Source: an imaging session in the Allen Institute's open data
# Held down by pictures, higher with a sideways gaze: VIP interneurons in a mouse that quit its task but kept running

VIP interneurons in the visual cortex are best known for following running and arousal. In a mouse that rarely stopped running, the ones described here mostly followed other things. Their activity varied more than threefold with which familiar picture was being shown. It doubled when the mouse held its eye to one side. And four of them were more active, and ramped up far more strongly before each picture, while the mouse was working for water.

The animal's behaviour helped to separate these influences. It worked for 34 minutes and then gave up, yet went on running at the same average speed while the same pictures went on flashing. The circuit can therefore be seen with and without the task, although the mouse that had quit was also less thirsty, with a wider pupil and eyelids about a tenth less open.

## The circuit and the experiment

VIP cells, named for the vasoactive intestinal peptide they make, are inhibitory neurons that mainly inhibit other inhibitory neurons. Their chief targets are somatostatin cells, which restrain the dendrites of excitatory cells and also inhibit VIP cells in return. Other work suggests that this mutual antagonism sets cortical gain: VIP cells dominate when the visual input is weak, somatostatin cells when it is strong (Millman et al., 2020). Running adds drive to VIP cells, with consequences that depend on what is on the screen (Dipoppa et al., 2018).

This Allen Institute session followed 21 VIP cells by two-photon calcium imaging, 175 µm deep in layer 2/3 of primary visual cortex, in one six-month-old male mouse. Twelve were compact cell bodies. Nine were dim or irregular and may be dendrites, though all are called cells here. Activity means fluorescence above a cell's quiet level, as a percentage of its resting brightness, with the surrounding glow removed. Bright cells weigh most in the averages.

One of eight natural pictures flashed for 250 ms, followed by 500 ms of grey, and repeated until it was replaced by another. Licking after a change earned water. A few flashes, 175 in the hour, were omitted. The mouse knew these pictures from 49 earlier sessions but had met omissions in only two. Five minutes of grey preceded and followed the task, and ten passes of a 30-second film ended the session.

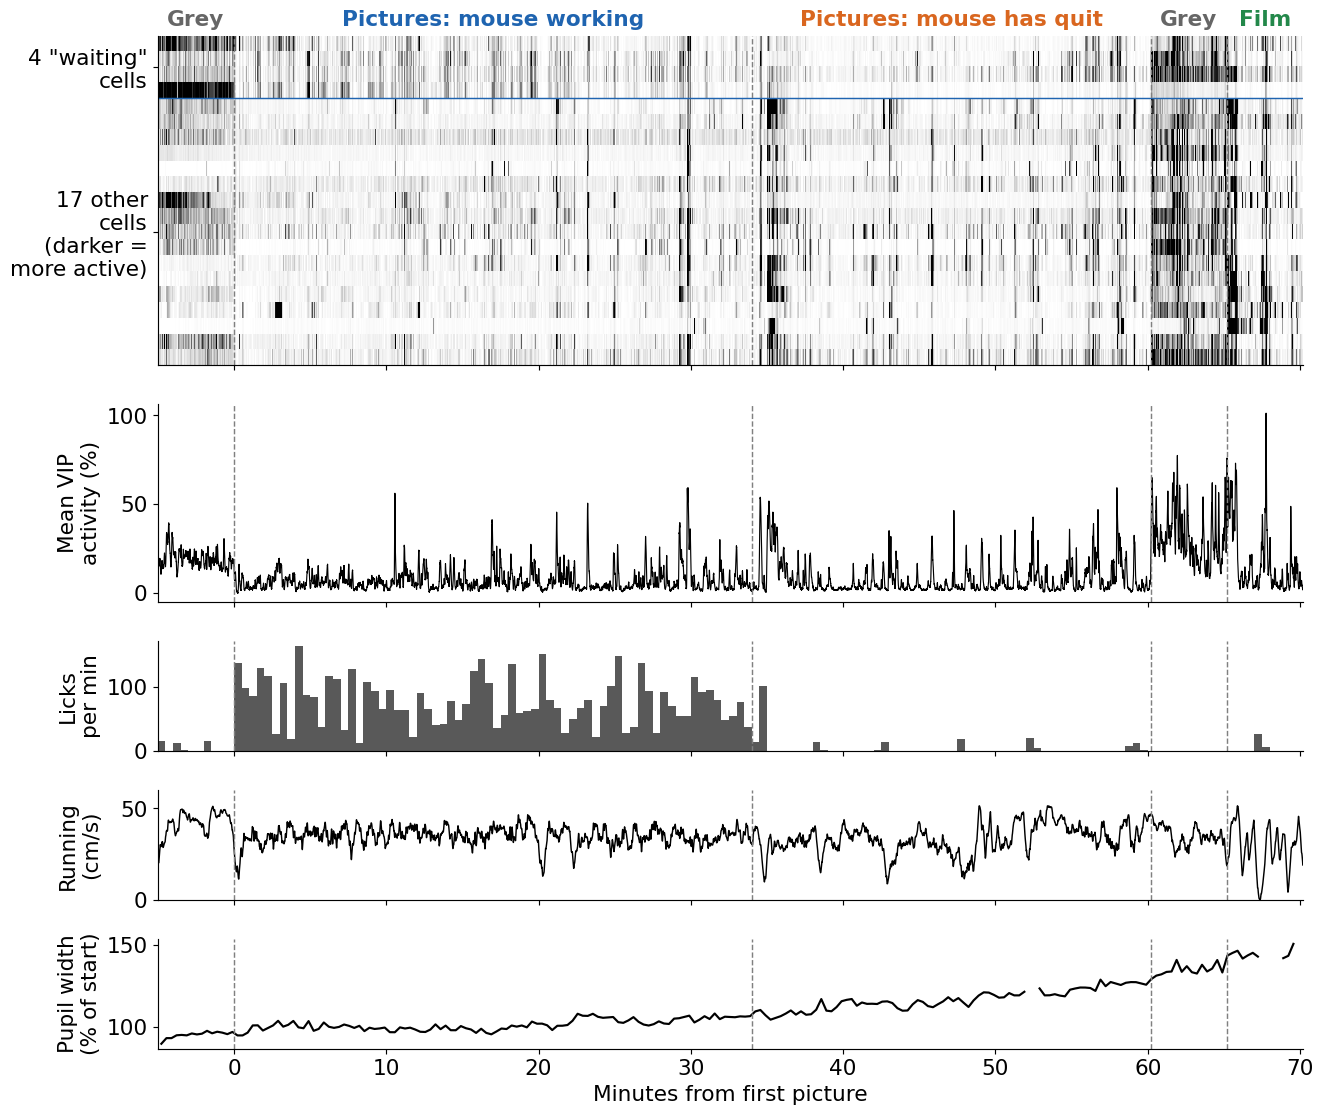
Up to its last reward the mouse caught 88 of 110 changes, though it often licked prematurely and also responded on 8 of 15 trials with no change. Afterwards it caught none of 152. It ran at 35 cm/s before quitting and 34 cm/s after, and its pupil widened by 26% over the hour, so it had not fallen asleep. Apart from a surge just after quitting, mean VIP activity was also nearly unchanged, at 7.0% before and 6.7% after. The obvious contrast in the overview is a different one: the cells were far more active in front of a blank screen than in front of pictures.

## 1. Each familiar picture holds the population at its own level

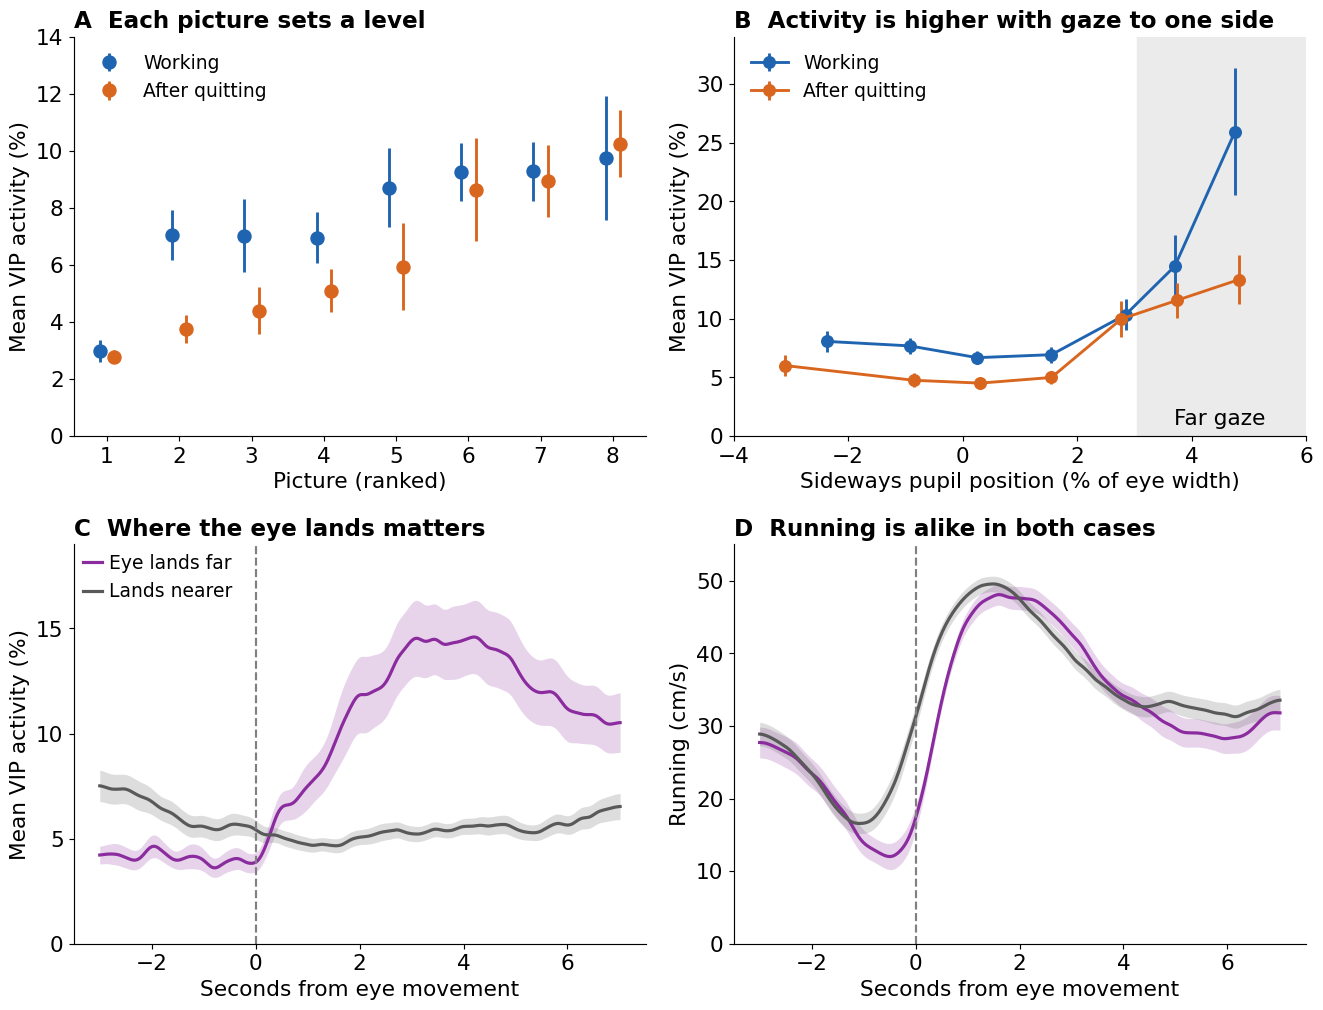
All 21 cells distinguished among the pictures. Mean activity ranged from 2.9% under the most suppressive picture to 10.0% under the most permissive (panel A; bars and bands show standard errors). During work, that one suppressive picture accounted for much of the range. The difference persisted through the grey gaps, so a repeating picture set a standing level of VIP activity. Running speed and pupil size were similar under all eight.

The cells agreed about the bottom of the ranking much more than the top. One picture gave the lowest activity in 19 of the 21 cells, whereas their highest activity was spread over five pictures. Clear excitation was the exception, although one cell rose by 7.5 percentage points at each flash of its favourite.

These preferences outlasted the task. A cell's profile across the eight pictures before quitting matched its own profile afterwards with a median correlation of 0.80, and other cells' profiles at about 0.4. Fourteen cells kept the same top picture, where shared tastes alone would give about six.

The likely mechanism is a shared brake. Somatostatin cells pool excitation from many neighbours, so a picture that drives this patch of cortex well should suppress nearly all its VIP cells together. Each cell's own excitatory inputs would then decide which of the milder pictures it favours. This is an inference, because somatostatin cells were not recorded.

## 2. The cells double their activity when the eye rests to one side

The eye of this head-fixed mouse made occasional sideways jumps and then drifted back. Across most of its range, eye position made little difference to the cells. In the outermost tenth of positions on one side, called far gaze here, activity averaged 13.5%, against 6.3% elsewhere (panel B). Seventeen of the 21 cells showed the increase, and it appeared both during work and after quitting. The other extreme of gaze had no comparable effect.

Eye jumps tended to come as the mouse sped up, which makes running the obvious rival. But after 56 jumps that landed far, activity rose from 4.0% to 11.2% over the next one to three seconds. After 135 jumps in the same direction that landed nearer the centre, it went from 5.8% to 5.0% (panel C). The mouse reached the same speed in both cases, 46 to 47 cm/s (panel D), and the difference held for jumps of equal size.

The cells were following where the eye stayed. Their activity built over about three seconds and, if the eye remained at far gaze, was still high ten seconds after its last jump. The brain did not shift appreciably under the microscope at these times.

Stimuli and behaviour together predicted 26% of the flash-to-flash variance in population activity in held-out stretches of the session. Gaze supplied about 11 points that no other factor could, and picture identity 9. Running and pupil fluctuations each added less than half a point. The mouse ran about nine-tenths of the time, so this concerns variations within running and says little about running versus true rest.

About a fifth of layer 2/3 VIP cells are known to respond around eye jumps (King et al., 2023). The effect here is more widespread and much longer lasting. The simplest guess is visual: turning the eye slides the scene across the retina, and this patch of cortex may end up facing something less suppressive, perhaps the edge of the screen.

Activity was higher at far gaze under all eight pictures, which would be surprising if the cells were simply meeting different picture details. The size of the rise did depend on the picture, from about 14 points under the most permissive to little more than one under the most suppressive, where activity went only from 3.2% to 4.6%. Activity was also higher at far gaze on the opening grey screen, 27% against 19%, though this rests on 21 seconds after a single eye jump. A non-visual signal related to eye position or attempted turning remains possible.

## 3. Four cells are more active and ramp more strongly while the mouse waits for a change

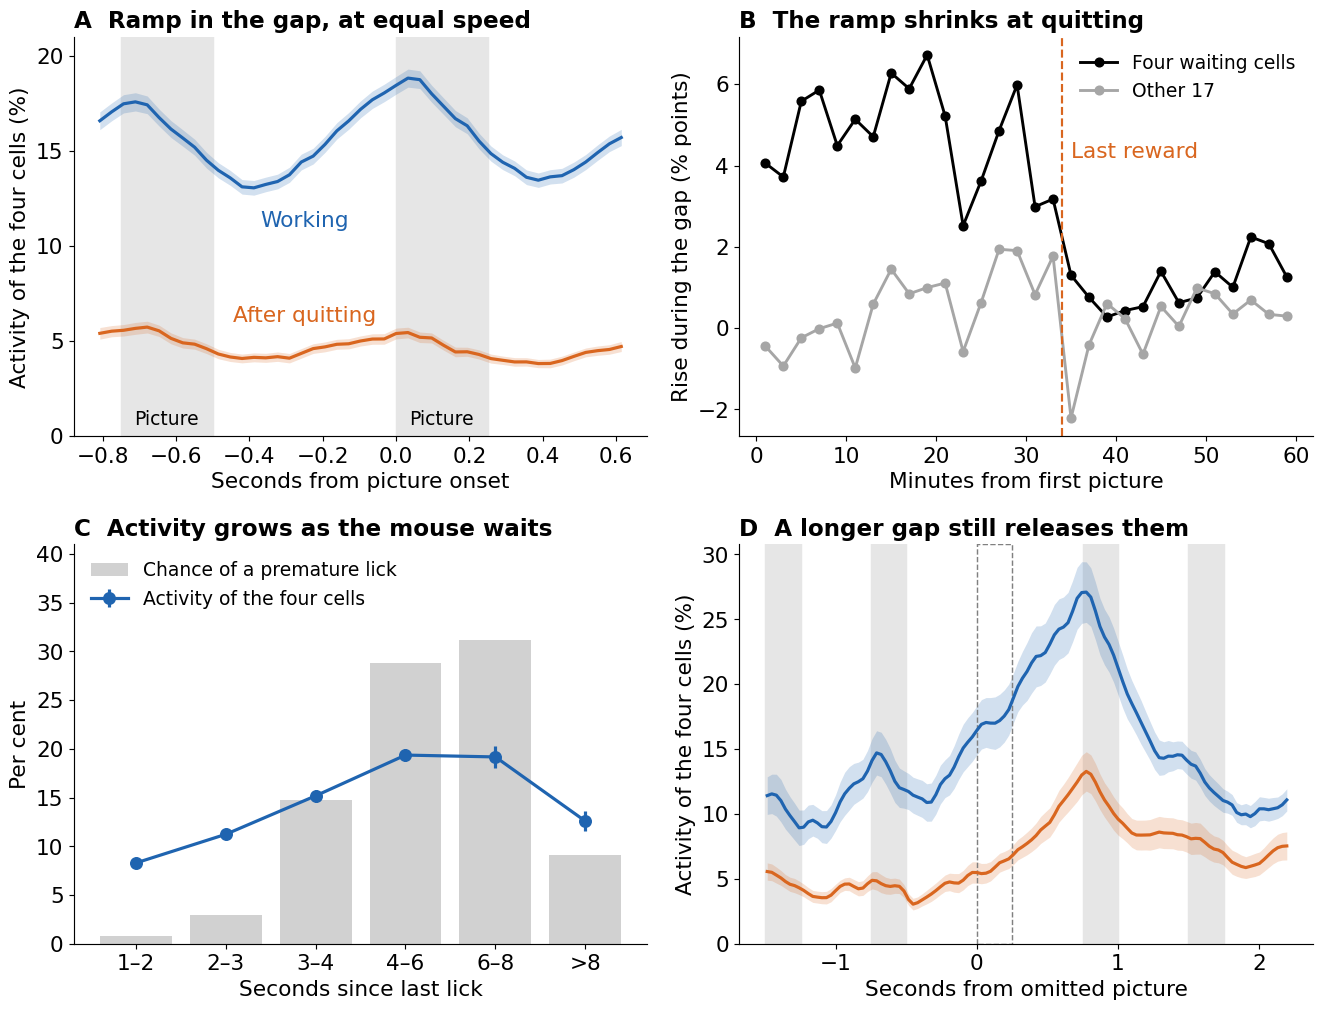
With familiar pictures, VIP cells are known to climb during each grey gap and fall when the next picture arrives (Garrett et al., 2020). Eleven cells did so here, and four others had the opposite rhythm. Among the eleven, four ramped more dependably than the rest, and the same four stood out in two separate sets of trials. These "waiting cells", two cell bodies and two possible dendrites, lay far apart in the field. They nevertheless fluctuated together, with a correlation of 0.48 among themselves and 0.26 with other cells, beyond what stimuli and behaviour explained. Three of them were among the four cells with no reliable gaze effect.

Between bouts of licking, the working mouse's waiting cells rose by 4.7 percentage points in each gap. After it quit they rose by 1.1. At matched running speed the figures were 5.0 and 1.1, and matching gaze or eyelid opening did not remove the difference. Their overall level fell along with the ramp, to about a third (panel A), whereas the other 17 cells held theirs, at 7.5% and 7.4% when the mouse was running and not licking.

The loss of the ramp was fairly abrupt, from 4.1 in the ten minutes before quitting to 0.7 in ten minutes shortly after (panel B). A single step described the time course better than a steady decline, accounting for 77% of its variance against 59%, and the best step fell within about four minutes of the last reward.

During work these cells also followed a slower clock (panel C). Their activity at picture onset was 8% one to two seconds after a lick, 19% after four to eight seconds, and 13% on the few occasions when the mouse had waited longer still. The chance of a premature lick took the same course: 1%, about 30%, then 9%. The pattern held at matched speed. The other cells showed only a shallow version, rising from 6% to between 8% and 9%.

A plausible reading is that the waiting cells receive an input reflecting readiness to respond, perhaps from frontal cortex or from cholinergic fibres. Such an input would raise their activity and with it their rebound from each picture, loosening inhibition on excitatory cells just as the next picture is due. After quitting they still responded to the longer gap of an omission, by 5.9 points against 10.3 during work (panel D), so they had not been lost from view.

Several results limit this reading. Their activity before a change did not predict whether the mouse would catch it. Both cell bodies lost more than half their resting brightness over the hour, which could be drift in focus. The firmer evidence comes from the two possible dendrites, which did not dim, but which regained about half their ramp in the last minutes without any return to work. The other 17 cells had also developed a small ramp shortly before quitting and then lost it, so the division is one of degree. And the mouse quit only once.

## 4. The omission response looks like the start of a much larger release

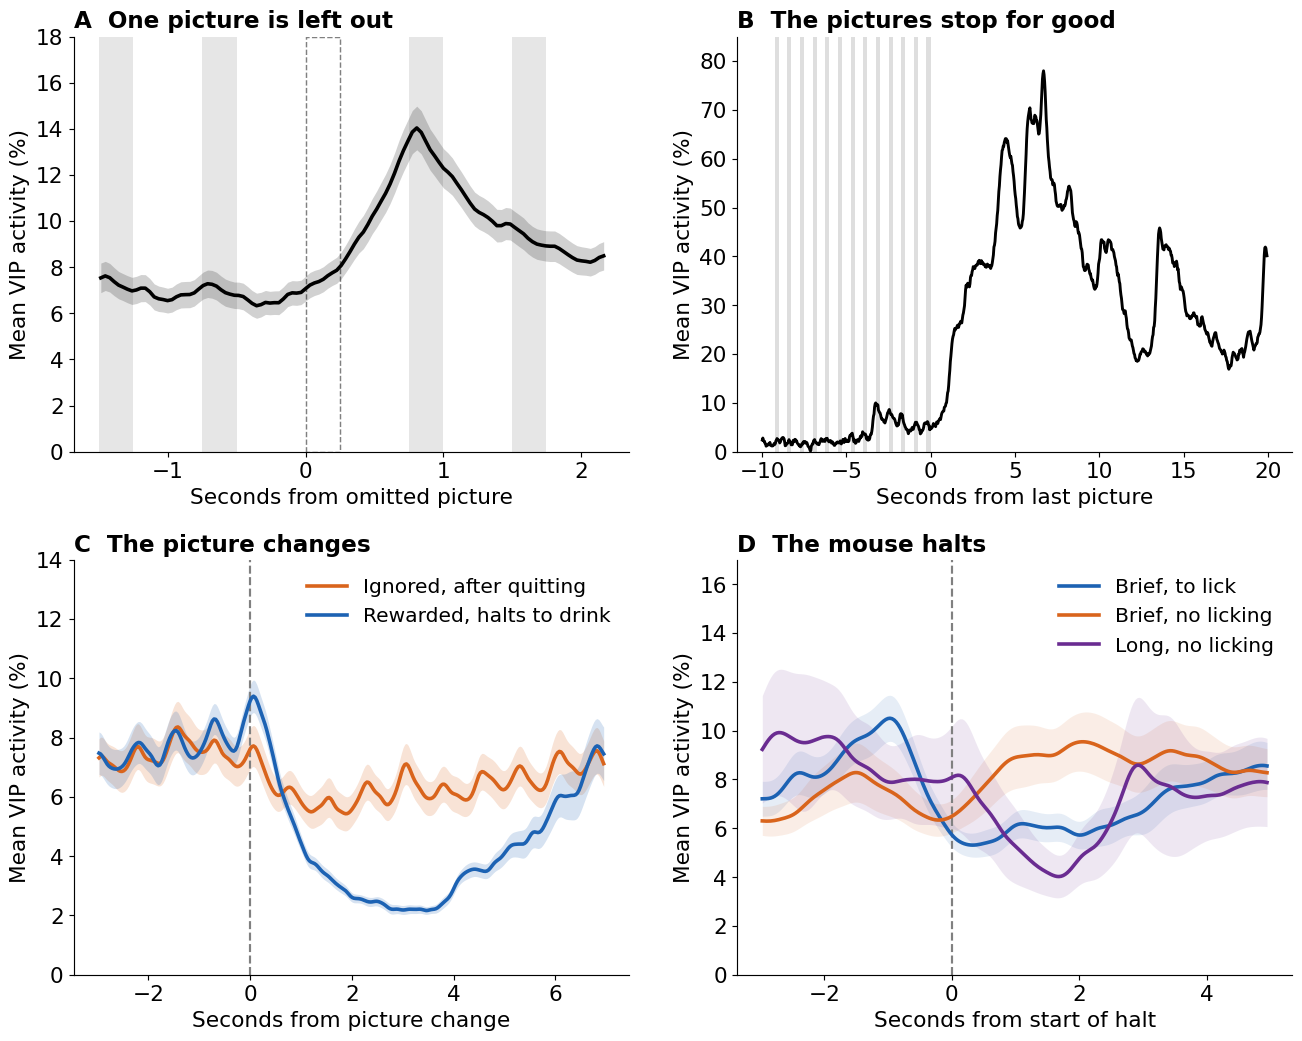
When a flash was omitted, 19 of the 21 cells kept climbing. Population activity roughly doubled, peaking about 60 ms after the next picture appeared, and then fell (panel A).

The end of the task showed where that climb leads when no picture interrupts it. Activity rose from 5% to an average of 53% between two and seven seconds after the last flash, with almost no change in running (panel B). Over the five grey minutes it averaged 31%, against 10% in the preceding five, and every cell was more active. The opening grey screen, before any picture had been shown that day, also gave more activity than the first minutes of the task, 19% against 6%.

No violated expectation is therefore needed to make these cells highly active. The economical explanation is that they are steadily driven in a running mouse, and that each picture applies a brake which takes seconds to wear off. Electrical recordings in the same task likewise found that visual cortical firing ramps straight through an omission without marking the missing onset (Nitzan and Buzsáki, 2025). An additional expectation signal cannot be excluded.

The omission response grew after quitting, from 3.6 to 9.5 points, but much of that difference reflects what the mouse was doing. During work, omissions that fell within a second of licking gave only 1.9 points. With the mouse running and not licking, the responses before and after quitting were 6.0 and 7.3, not reliably different. What remained was a growth with time, clearest late in the hour.

## 5. Activity falls after picture changes, licks and long halts

During work, a picture change, a halt, licking and water all arrive within a second. Quitting pulled some of them apart. Across 136 changes that the mouse ignored, with running and pupil steady, activity fell by about a quarter, from 7.6% to 5.6% (panel C above). Fourteen cells fell significantly, and comparable repeats of the same picture produced no fall. Recovery took several flashes. Probably the incoming picture recruits excitatory cells that have not yet adapted, and they apply the brake more firmly.

Rewarded changes brought a deeper fall, from 8.6% to 2.5% over the following one to three seconds. Twenty cells decreased and none increased. This differs from the cortex-wide activation of VIP cells by reward that Szadai et al. (2022) found in mice learning an auditory task. But the fall need not be a response to water, because this highly trained mouse also slowed from 46 to 6 cm/s to drink.

Stopping for that long was enough to quiet the cells. In 21 halts of more than 1.5 seconds without licking, after quitting, activity dropped from 9.3% to 4.3% (panel D). On the 13 occasions when the mouse stood still beyond two seconds it averaged 2.5%, as low as after a reward. This fits the known drive that running gives to VIP cells.

Brief halts lowered activity only when the mouse licked. In 80 brief halts to lick during work, with no picture change or water, it fell from 8.7% to 5.4%. In 81 brief halts without licking, after quitting, it barely moved, from 7.3% to 7.6%. A guess consistent with the waiting cells is that making a response discharges the readiness that had been building.

## 6. The cells fluctuate together and occasionally erupt

During the task, all 210 pairs of cells were positively correlated, with a mean of 0.36. Accounting for picture, gaze, running, pupil, licking and brain motion lowered this only to 0.30. The cell bodies alone were nearly as correlated as the whole set. Pairs that were closely coupled during work tended to remain so after quitting, the two patterns correlating at 0.73.

On 18 occasions in the hour, more than half the cells were simultaneously in the top 2.5% of their own range. This never happened when their activity was shifted in time relative to one another. The eye was well tracked for 11 of these bursts, and 8 began at far gaze, where chance predicts about one.

The longest episode came a minute after the last reward, just as a final bout of unrewarded licking ended. For 45 seconds the population averaged 34%, its grey-screen level, although pictures were still flashing and the eyelids were almost fully open. It is tempting to see this as a signal of giving up. However, the pupil could be followed only intermittently and was at far gaze for nearly half of that time, so gaze may explain part of it.

Mutual inhibition offers a possible reason for such collective behaviour. Once enough VIP cells are active to weaken the somatostatin cells, the brake eases on all of them, and a small push can become a burst. A common input that was not measured would serve equally well.

## 7. A film drives the cells at first, and two keep responding

Not every visual stimulus was suppressive from the start. The film's onset raised activity from 31% to 85% within about a second, even as the mouse came to a stop. Activity averaged 50% on the first pass and 27% on the second. Over the remaining eight it averaged 11%, well below the grey-screen level, with one large resurgence.

Two cells kept responding at the start of all ten passes. Their time courses correlated at 0.55 and 0.66 from pass to pass. The mouse stood still through the opening seconds on seven passes, but both cells also responded on the other three. Their rise began just before each restart, so they probably receive excitation tuned to something in the scenes and not only to the cut.

The fading population response resembles the known preference of VIP cells for novel over familiar pictures (Garrett et al., 2020), although the mouse had probably seen this film in earlier imaging sessions. With only one film onset, it could equally be a passing startle.

## What this suggests about the circuit

In this mouse, VIP activity behaved like a balance between a steady drive, which faded during longer halts, and a visual brake. Picture identity, a picture change and the time since the last flash each appeared to adjust the brake, and they did so when the mouse was no longer working. Gaze may have acted the same way. Quitting left the population mean almost untouched and showed up mainly in a few cells, which became less active and lost most of their ramp.

If these cells disinhibit their neighbours as other work indicates, this patch of cortex was most disinhibited when there was least to see, with a smaller contribution while the mouse was preparing to act. The measurements come from one field in one animal, and the connections offered to explain them were not tested.

